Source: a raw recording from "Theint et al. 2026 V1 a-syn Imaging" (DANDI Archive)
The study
Lewy body dementias involve alpha-synuclein aggregates in cortical neurons and impaired visual perception. The authors injected primary visual cortex (V1) of Thy1-jRGECO1a mice with alpha-synuclein pre-formed fibrils, which seed aggregates, or a control solution, and imaged the awake mice through a cranial window over the following months.

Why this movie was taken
It is one of many recordings made to measure spontaneous and visually evoked activity; nobody chose it for what it shows. The head-fixed mouse faces a black screen, 3 months after injection; the file does not say which injection. Two-photon imaging of upper-layer V1; the red calcium indicator jRGECO1a brightens in neurons and their processes when they fire and does not report aggregates. Left: fluorescence, fixed contrast. Right: dF/F of the same field against each pixel's 30th percentile in the clip, black 0% to white +87%, smoothed, dim pixels damped; faint flickering grain is photon noise. The clip is 59.6 s of a longer recording, 150 frames 0.4 s apart, each averaging 4 raw frames, so faster events blur. Frames are rigidly aligned; motion in depth remains and bleaching is uncorrected. Pixels are 1.1 µm; the picture may be rotated or mirrored.

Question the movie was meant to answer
Without a patterned visual stimulus, which cells change in brightness, when, how often, and how are those changes distributed over the field and in time?

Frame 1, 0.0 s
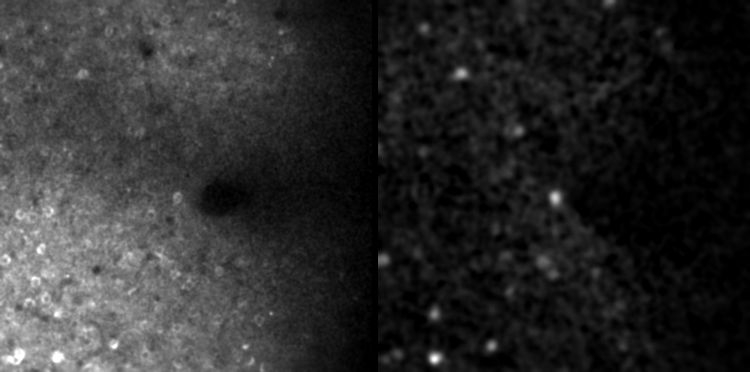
This is upper-layer visual cortex in an awake mouse, where excitatory neurons sit in a dense felt of dendrites and axons, the neuropil. When a neuron fires, calcium enters through voltage-gated channels and jRGECO1a brightens, then fades over hundreds of milliseconds as calcium is cleared. Many somata appear as rings because the indicator is largely kept out of the nucleus. The dark oval mid-field is probably a blood vessel, and tissue beyond it is too dim to judge, so silence there means little.

With only a black screen, firing must come mainly from recurrent cortical input, ongoing thalamic drive and behavioural state. Alpha-synuclein is a presynaptic protein, so seeded aggregates could alter this activity, but this mouse's injection is unknown and aggregates are not visible.

At the start the network is sparsely active: roughly ten scattered soma-sized spots are above their own baseline, most strongly a cell beside the oval and one among the bright somata in the lower corner, while most visible rings and the neuropil stay near baseline. Neurons appear to be firing individually rather than as a population. Several resting-bright somata show no matching dF/F, so their brightness probably reflects indicator level or steadily high calcium.

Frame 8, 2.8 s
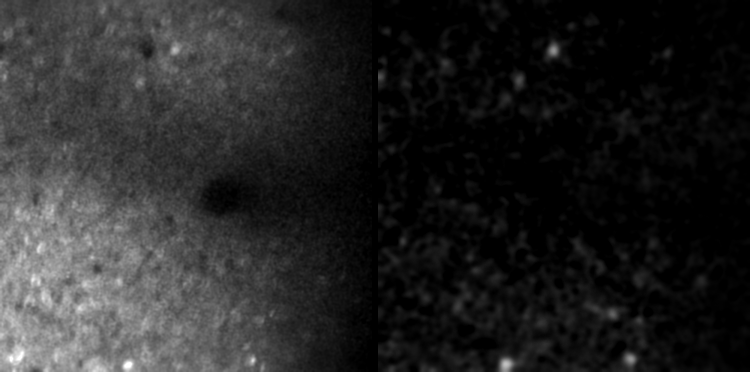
Activity passes from one small set of neurons to another, with one brief field-wide rise among them. The cell beside the oval is back near baseline by 0.4 s, while the rings are still sharp, so its calcium had probably been cleared after a brief burst. A closely spaced pair in the lower field brightens at 0.4 s and is largely gone by 0.8 s.

At 1.2 s the neuropil rises from about 4% to 15% above baseline and a lower-left soma goes beyond the top of the dF/F scale, then drops by 1.6 s. Which rings are sharp also changes at that step, so shared firing and brain motion cannot be separated there.

The clearest small group follows at 1.6 to 2.0 s: two neighbouring somata left of the oval rise together, with a third cell further down that trails a thin process, probably a dendrite. Another soma joins at 2.0 s. The neuropil is falling by then, so shared local input could explain this timing better than a population event, but one coincidence cannot establish it.

By 2.8 s those cells are dark and others stand out near the upper and lower edges. The rings have smeared, suggesting that the brain moved, so part of this late turnover may be cells leaving or entering focus.

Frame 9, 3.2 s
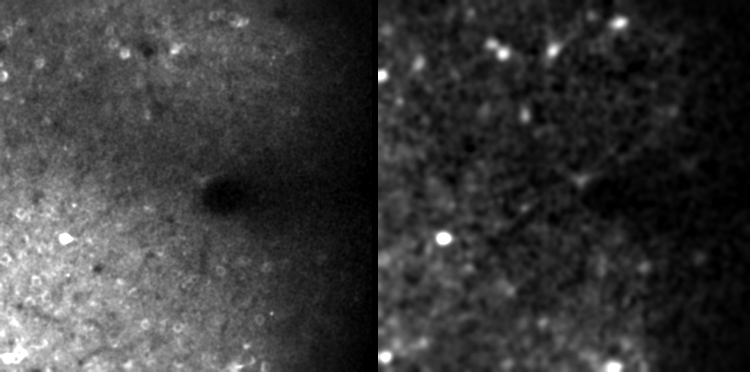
The network appears to shift from sparse firing to broad recruitment, but the plane has changed in the same step, so the cause is uncertain. A soma in the lower left goes from near baseline to beyond the top of the dF/F scale, its whole body filled with signal. No ring marks that cell in any earlier frame, including the sharp ones, so it may have come into focus as well as fired. A group of somata along the upper edge, including a close pair, brightens in the same frame, as do cells at the lower edge, while one upper cell stays active from 2.8 s.

The neuropil rises to about 18% above baseline, slightly more than at 1.2 s. That fits many axons and dendrites becoming active together. The dim tissue and the dark oval brighten by roughly 10%, so out-of-focus fluorescence carries the rise across the field.

The rings are sharp again after the smear, but they form a different pattern, as expected if the brain settled at another depth. Axial shifts of several micrometres occur in awake head-fixed mice (PMC7318612). Arousal could also be involved, although running had little overall effect on baseline firing of V1 pyramidal cells in darkness (PMC5946730), and behaviour is not shown.

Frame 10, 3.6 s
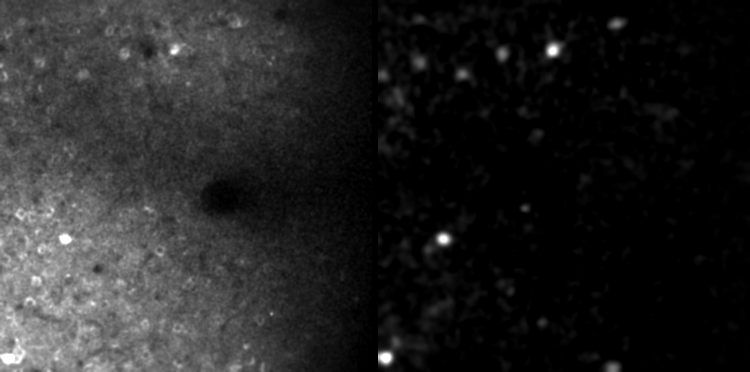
The broad recruitment collapses within 0.4 s, leaving a few neurons with high calcium. The neuropil falls from about 18% to 1% above baseline almost everywhere at once, while the strongest soma in the lower left stays saturated with a slightly smaller core. An upper soma and one in the lower corner also stay strongly elevated, whereas the close upper pair and the cells at the upper and lower edges fade, so the cells probably differ in how long they fired or how much calcium they took in.

So fast a neuropil fall is near the limit for this indicator, whose half-decay in Thy1-jRGECO1a visual cortex was 110 to 180 ms (PMC6181368). A brief population event that had ended early in the 3.2 s frame could clear to this extent.

Most rings sharp at 3.2 s remain sharp, so the fall itself is not mainly loss of focus. The change of plane came one step earlier, with the rise. How much of that rise was firing therefore remains open, whereas the lower-left soma's high calcium now persists in a steadier plane.

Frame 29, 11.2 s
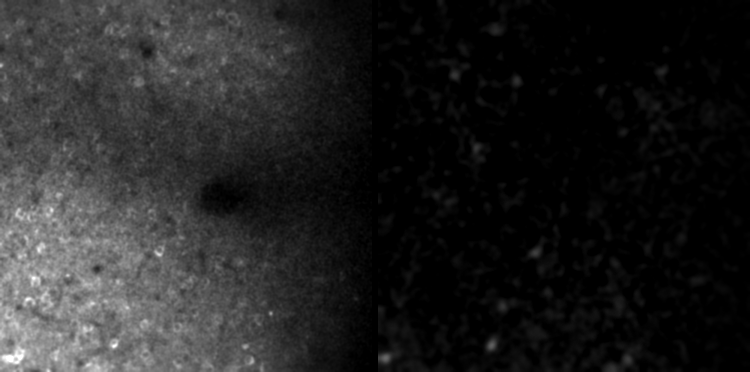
The bursting neurons clear their calcium at different times, then new cells burst one or a few at a time. The lower-left soma stays near saturation to 4.0 s, drops to about 30% by 4.4 s and rises again, weakly, at 5.2 to 5.6 s, so it probably kept firing on and off. The corner cell remains saturated to 5.6 s. With a half-decay of 110 to 180 ms in this mouse line (PMC6181368), such plateaus need continued spiking rather than slow clearance.

At 6.4 s three separated neurons peak together: a different lower-left soma saturates, and cells at the upper and lower edges are nearly as strong. The lower-left one remains visible after its signal has fallen, so this was probably a real burst. An upper soma saturates at 7.6 s, fades by 8.0 s and rises again at 8.4 s with its ring in view. At 9.6 s another lower-left soma saturates and is weaker again by 10.0 s.

The neuropil rises by about 10% at 6.0 to 6.8 s and at 10.0 s, then is near baseline at 11.2 s. Shared input could explain the first rise, when several cells burst, but somata also burst at 7.6 s with little neuropil signal.

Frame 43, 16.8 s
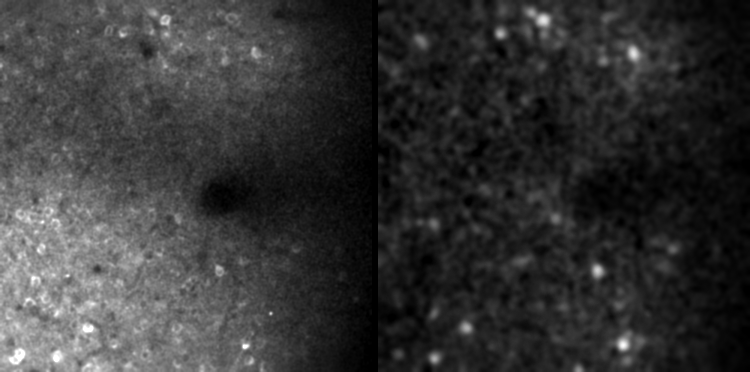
The network fires strongly twice, with a deep lull between, and different neurons lead each time. A soma in the left mid-field and one in the lower field are up at 12.0 s. At 12.8 s the neuropil is about 11% above baseline, a lower-field soma and one near the lower corner saturate, and a left mid-field pair rises. By 14.0 s almost everything is at baseline.

At 14.8 s an upper-edge soma saturates and the lower-field neuron of 12.0 s is strong again. The whole field then falls to its dimmest level of the clip so far, about 6% below its usual baseline at 15.6 s, although the rings stay as sharp as before, so loss of focus does not explain the lull.

At 16.0 s the neuropil jumps to about 13%. The lower-field neuron peaks for a third time, the neuron below the oval joins it, and a left mid-field soma saturates for one frame. The neuron below the oval is still up at 16.8 s with its ring in view throughout, when another lower-field cell and several upper somata peak. Shared excitatory drive fits this second rise, but the rings change at 16.0 s, so motion could contribute to its onset.

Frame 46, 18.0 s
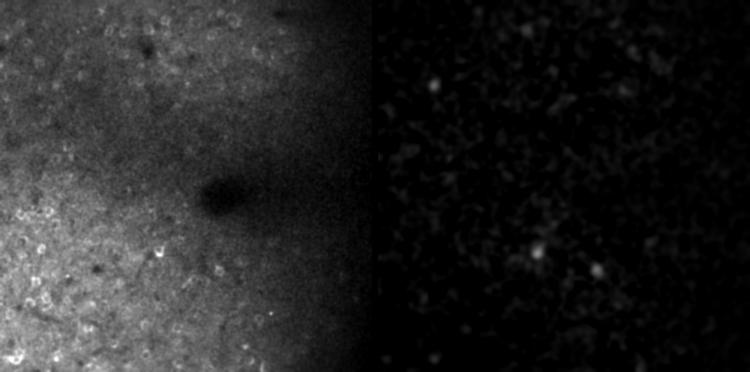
The late rise in firing breaks up within about a second, as each active neuron fades on its own schedule and a few new ones take over. A lower-left soma stays strong through 17.2 s, weakens at 17.6 s and is nearly at baseline by 18.0 s, as expected for calcium clearance after a burst. A close pair in the left mid-field brightens only at 17.2 s. The soma below and left of the oval starts to rise at 17.6 s and is the strongest cell at 18.0 s, so it was probably firing while its surroundings dimmed. The lower-field neuron to its right is strong at 16.8 s, low at 17.2 s and partly back at 17.6 s. Its ring stays faintly visible in between, so a second, weaker bout of firing is the likelier reading, although a small depth shift could add to the dip.

The neuropil stays near 15% above baseline through 17.6 s and is about 2% at 18.0 s. Many of the same rings remain sharp. This indicator's half-decay in Thy1-jRGECO1a visual cortex was 110 to 180 ms (PMC6181368), so clearance can explain such a fall if shared firing stopped early in that step. A field-wide optical change would look similar.

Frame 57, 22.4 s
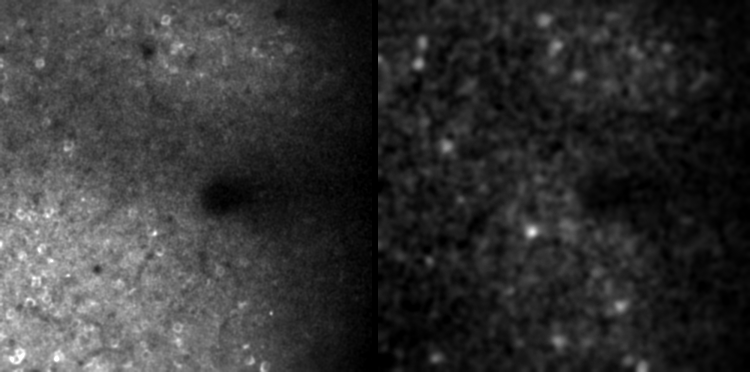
The population swings twice between near-silence and broad, moderate activity, and the strongest cells do not all follow the swings. The cell below and left of the oval has lost most of its signal by 18.8 s, as expected for calcium clearance after firing. At 19.6 s somata at the upper edge, left mid-field and lower field rise together with the neuropil, to about 11% above baseline. By 20.0 s most have faded, but a lower-field cell, the one that fired repeatedly from 12.0 to 16.0 s, has become the strongest, and by 20.8 s almost everything is low.

At 21.2 s a lower-edge soma saturates and a left mid-field soma is strong while the neuropil has only begun to rise. An upper-left soma saturates at 22.0 s, when the repeating lower-field cell is up again, and falls within one step. At 22.4 s the neuropil peaks near 14% and a compact bright spot stands out left of the oval. It lies just above the neuron active at 18.0 s, so it is probably another cell or a process.

Shared input could lift neurons and neuropil together, yet single cells also saturate ahead of the field. Some rings come and go with the swings, so motion in depth may exaggerate the apparent recruitment.

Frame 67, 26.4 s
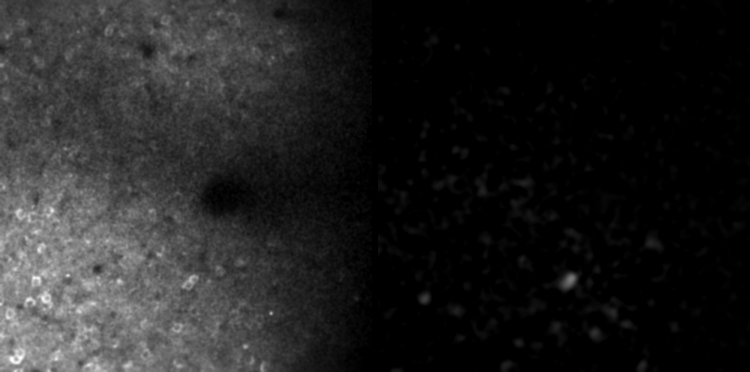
One neuron below the oval fires in three bouts within about two and a half seconds, the clearest repeated activity so far. It is strong at 22.8 s, low at 23.2 s, beyond the top of the dF/F scale at 23.6 s, low again at 24.4 s, and saturated at 24.8 and 25.2 s before fading over the next second. Its ring stays in view at both dips, so renewed spiking explains the peaks better than movement in and out of focus.

Other cells burst around it. At 22.8 s an upper soma and the compact spot left of the oval saturate, at 23.6 s a lower-edge soma does, and at 24.8 s a soma left of the oval does. The neuropil rises with the later peaks, to about 14% at 23.6 s and 18% at 25.2 s, and falls to 3% at 23.2 s. Shared input arriving in pulses fits this, though motion could still contribute to the field-wide part.

As the last bout fades, a soma just left of the neuron rises at 25.6 s and saturates at 26.0 s. By 26.4 s its elongated signal, over two touching rings, is nearly the only one left, and the neuropil is at baseline.

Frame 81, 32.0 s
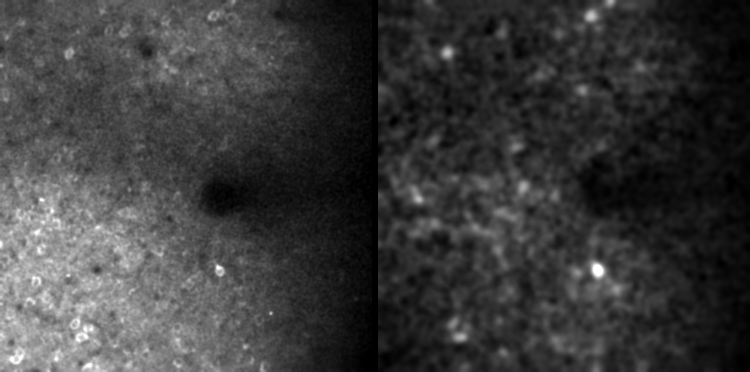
The network falls almost silent and is then recruited broadly twice, from 28.8 and at 32.0 s, with different neurons leading. At 27.2 s little is active beyond two neighbouring lower-left somata. The stronger of them, already raised at 26.4 s, peaked at 26.8 s.

A lower-edge soma is faint at 28.4 s and saturates at 28.8 s, as the neuropil jumps from just below baseline to about 12%. It had no clear ring beforehand and is lost afterwards, so it may partly have come into focus. At 29.2 s it is fading and an upper-edge soma saturates. That neuron's ring stays visible from before the peak to well after it, so its rise is better evidence of a burst.

After a weaker neuropil rise near 30.4 s the field is low at 31.2 s. At 32.0 s the neuropil rises again, to about 19%, and the neuron below the oval that fired from 22.8 to 25.2 s saturates in one step, its ring visible just before. The upper-edge soma of 29.2 s remains visible but weak while its immediate neighbour is up, which favours individual firing over a uniform optical change.

Shared drive could produce both swings, but several rings change at each onset, so depth motion probably still contributes.

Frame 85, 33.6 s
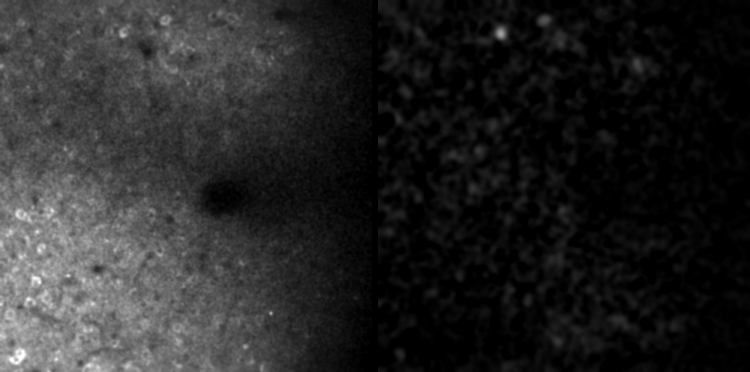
The broad recruitment dissolves over about 1.5 s, with neurons peaking one after another before the network goes quiet. The neuron below the oval drops from saturation to a modest signal by 32.4 s while its ring stays visible, so its fall probably reflects calcium clearance after a brief burst, though a small depth shift could steepen it. As it fades, a soma left of the oval, already slightly raised at 32.0 s, reaches its peak, then weakens by 32.8 s. An upper-edge soma stays strong through 32.8 s, and a different cell farther left of the oval rises only at 33.2 s.

The lower-field pair is less trustworthy: its rings and its dF/F vanish together at 32.8 s, suggesting it left focus.

The neuropil declines in steps, then drops across the field at 33.6 s, leaving mainly two upper somata. Shared input may have ended, but resting fluorescence also dims in that last step, so motion or another optical change could exaggerate the silence.

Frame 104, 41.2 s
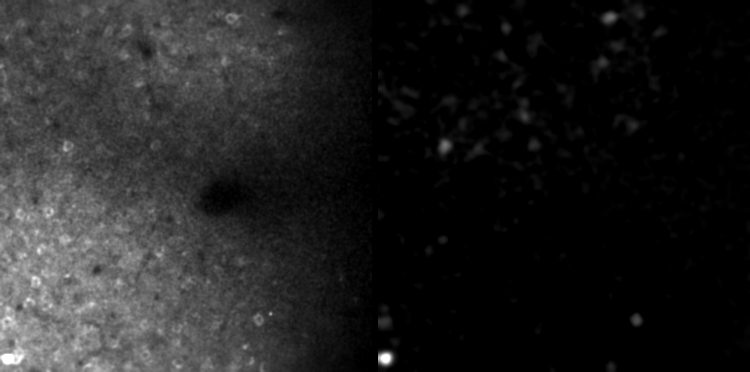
Activity passes through different small sets of neurons, then a change of plane accompanies two bright cells. At 34.4 s a lower-field soma trailing a thin process and an upper soma are strong for one frame. A neuron left of the oval peaks at 35.6 s with the neuropil at about 11%. By 36.0 s another above it has joined and a lower-field soma saturates. All of this collapses at 36.4 s, when the neuropil drops below its baseline. It rises again to about 9% at 37.2 to 37.6 s with hardly any soma active, so this is a separate, weak rise, perhaps from axons and dendrites whose somata lie elsewhere.

Another set is up at 38.8 s: an upper soma, one below and left of the oval, and several toward the lower edge. From 39.6 s the lower-left and corner somata that stood out at 3.2 s brighten again, both saturating by 40.0 s. The pattern of sharp rings by 40.0 s again resembles that at 3.2 s, so the brain had probably returned to that depth and carried both cells into view. Firing still matters: the lower-left cell is weak by 40.8 s and almost gone by 41.2 s, whereas the corner cell stays saturated while the surrounding tissue dims.

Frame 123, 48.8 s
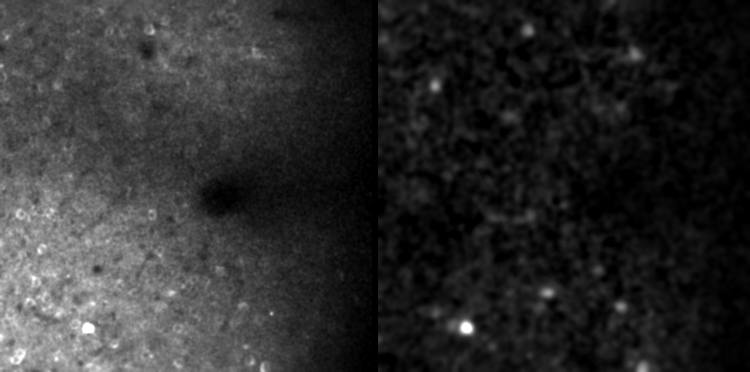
The corner neuron clears its calcium while a few other cells burst, and broad recruitment returns only at the end. The corner cell is still saturated at 42.0 s, weaker by 42.4 s and near baseline at 43.6 s. Rings remain visible at the corner, so this is probably recovery rather than loss of focus. The upper-edge soma that burst at 29.2 s saturates again at 41.6 s while the neuropil is low, evidence that it fires independently of the field.

At 42.4 s the neuropil is modestly raised, by about 6%, with a lower-edge pair elevated and a faint streak alongside that may be a dendrite. One lower-edge cell saturates at 42.8 s, after the field has begun to fall. A lower-left neuron is raised at 43.2 to 44.8 s, strongest in the last of these frames. At 45.2 s a different lower-left neuron, the one that burst at 6.4 s, is strong and fades by 46.4 s. Only weak signals remain at 47.6 s.

That same neuron starts up again at 48.0 s. At 48.4 s it is nearly saturated as the neuropil jumps to about 11%, with an upper-edge soma saturating and an upper-left one close to it. By 48.8 s those two have fallen while the lower-left body is saturated. This fits a brief shared drive on top of a longer burst in one cell.

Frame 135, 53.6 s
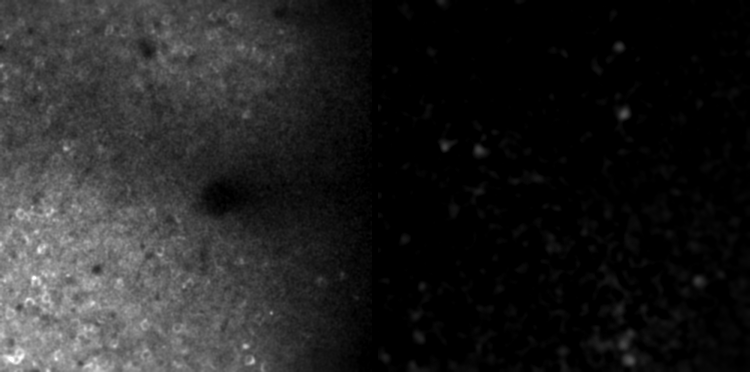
The broad recruitment breaks up over about two seconds, while one neuron fires a second bout, and the network then goes nearly silent. The lower-left neuron stays saturated through 49.2 s, weakens at 49.6 s and is close to baseline at 50.0 s, although its body remains visible. It is strongly up again at 50.4 and 50.8 s and low by 51.2 s. With a half-decay of 110 to 180 ms in this mouse line (PMC6181368), that is better read as renewed spiking than as slow clearance. Others turn over around it: the neuron below the oval peaks at 49.2 s and is lost by 50.4 s, and a lower-edge soma peaks at 49.6 s.

The neuropil follows a similar course, about 9% above baseline until 49.6 s, at baseline at 50.0 s, about 7% at 50.4 s and low from 51.2 s. Shared input could have paused and returned. Many lower-left rings remain sharp through the dip, so complete loss of focus is unlikely, though an optical change could deepen it.

By 53.6 s a neighbouring pair up and left of the oval and two upper somata are modestly raised with little neuropil signal, suggesting sparse individual firing rather than renewed recruitment.

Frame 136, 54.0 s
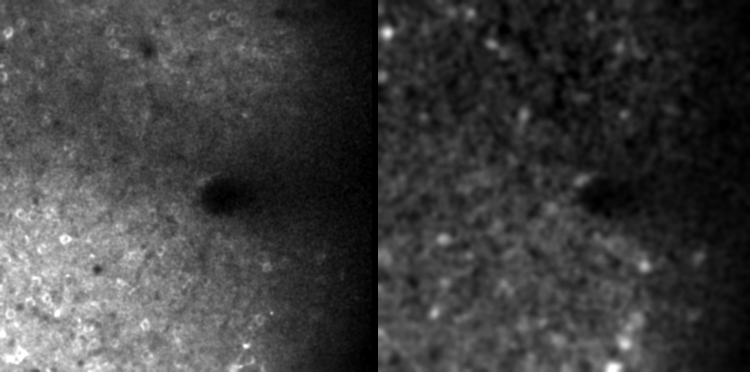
Nearly the whole field brightens within one 0.4 s step, but the plane has clearly moved, so this is weak evidence that the network was recruited. The neuropil goes from near baseline to about 22%, the largest rise of the movie so far, and most strongly in the lower field. The pair up and left of the oval, active at 53.6 s, disappears along with the ring that marked one of them. A soma in the upper left corner comes into view, and at the lower edge a clear ring gives way to thin, angled lines, probably dendrites. The oval's margin changes too.

The ring pattern matches that at 3.2 s better than any other distant frame, and the soma bright in the lower left is the same cell that saturated at 3.2 and 40.0 s. The brain has probably returned to one particular depth for a third time, bringing that neuron into view.

A real surge of shared input could be mixed in. If the mouse was running, that alone need not raise excitatory firing much: running had little overall effect on baseline activity of V1 pyramidal cells in darkness (PMC5946730). No neuron that stays in focus rises strongly, so the new somata could be bright cells entering the plane rather than cells that have just fired.

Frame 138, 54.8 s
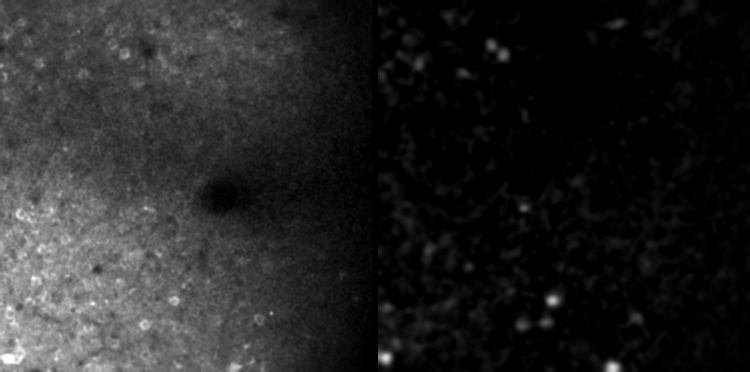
The field-wide rise fades over two steps, and beneath it a few neurons probably fire brief bursts of their own. At 54.4 s two upper-left somata brighten sharply, then lose nearly all their signal by 54.8 s although their rings remain visible. A lower-field soma does the same more slowly: its ring is present at 54.0 s, its body brightens at 54.4 s and it is only partly faded at 54.8 s. Because these cells stay in view, firing followed by calcium clearance explains them better than cells crossing the plane, so some real recruitment probably accompanied the movement suspected at 54.0 s. Just up and right of that lower-field soma, another is faint at 54.4 s and strong at 54.8 s, but its ring emerges only then, so it may have come into focus.

The neuropil, still about 13% above baseline at 54.4 s, is near baseline by 54.8 s. Many rings hold between these two frames, so clearance after shared firing could explain much of this drop. The lower-left soma and the signal on the oval's rim vanish with it, and that soma's ring is lost too, so a small depth change may exaggerate the fall.

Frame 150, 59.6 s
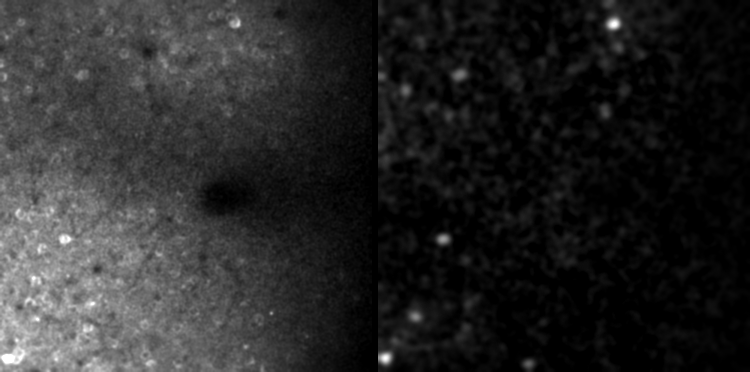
The network ends the minute in sparse, rotating activity, with individual neurons firing and only weak field-wide rises. The lower-field soma that was strong at 54.8 s is low at 55.2 s, up again at 55.6 s and fades unevenly to 57.2 s, probably through further bouts of firing.

The lower-left soma seen at 3.2, 40.0 and 54.0 s is strong from 55.6 to 56.4 s, near baseline at 57.2 s and up again at 59.6 s. It appears mainly when the ring pattern resembles that at 3.2 s, but its rises and falls during this stretch are probably partly firing. An upper soma saturates at 56.0 s and remains strong at 56.4 s. Another upper soma, the one that burst at 7.6 s, rises at 58.0 s, saturates at 58.4 s and is weak by 58.8 s with its ring in view. The lower-left neuron that saturated at 48.8 s fires again from 58.4 to 59.2 s. An upper-edge neuron, previously saturated at 29.2 and 41.6 s, is strongest at 59.6 s.

The resting-bright corner cell repeatedly alternates between higher and lower signal, so depth motion could mimic its bursts. The neuropil rises only modestly, to about 7% around 56.4 s and 9% at 59.2 s, giving little evidence of shared drive.

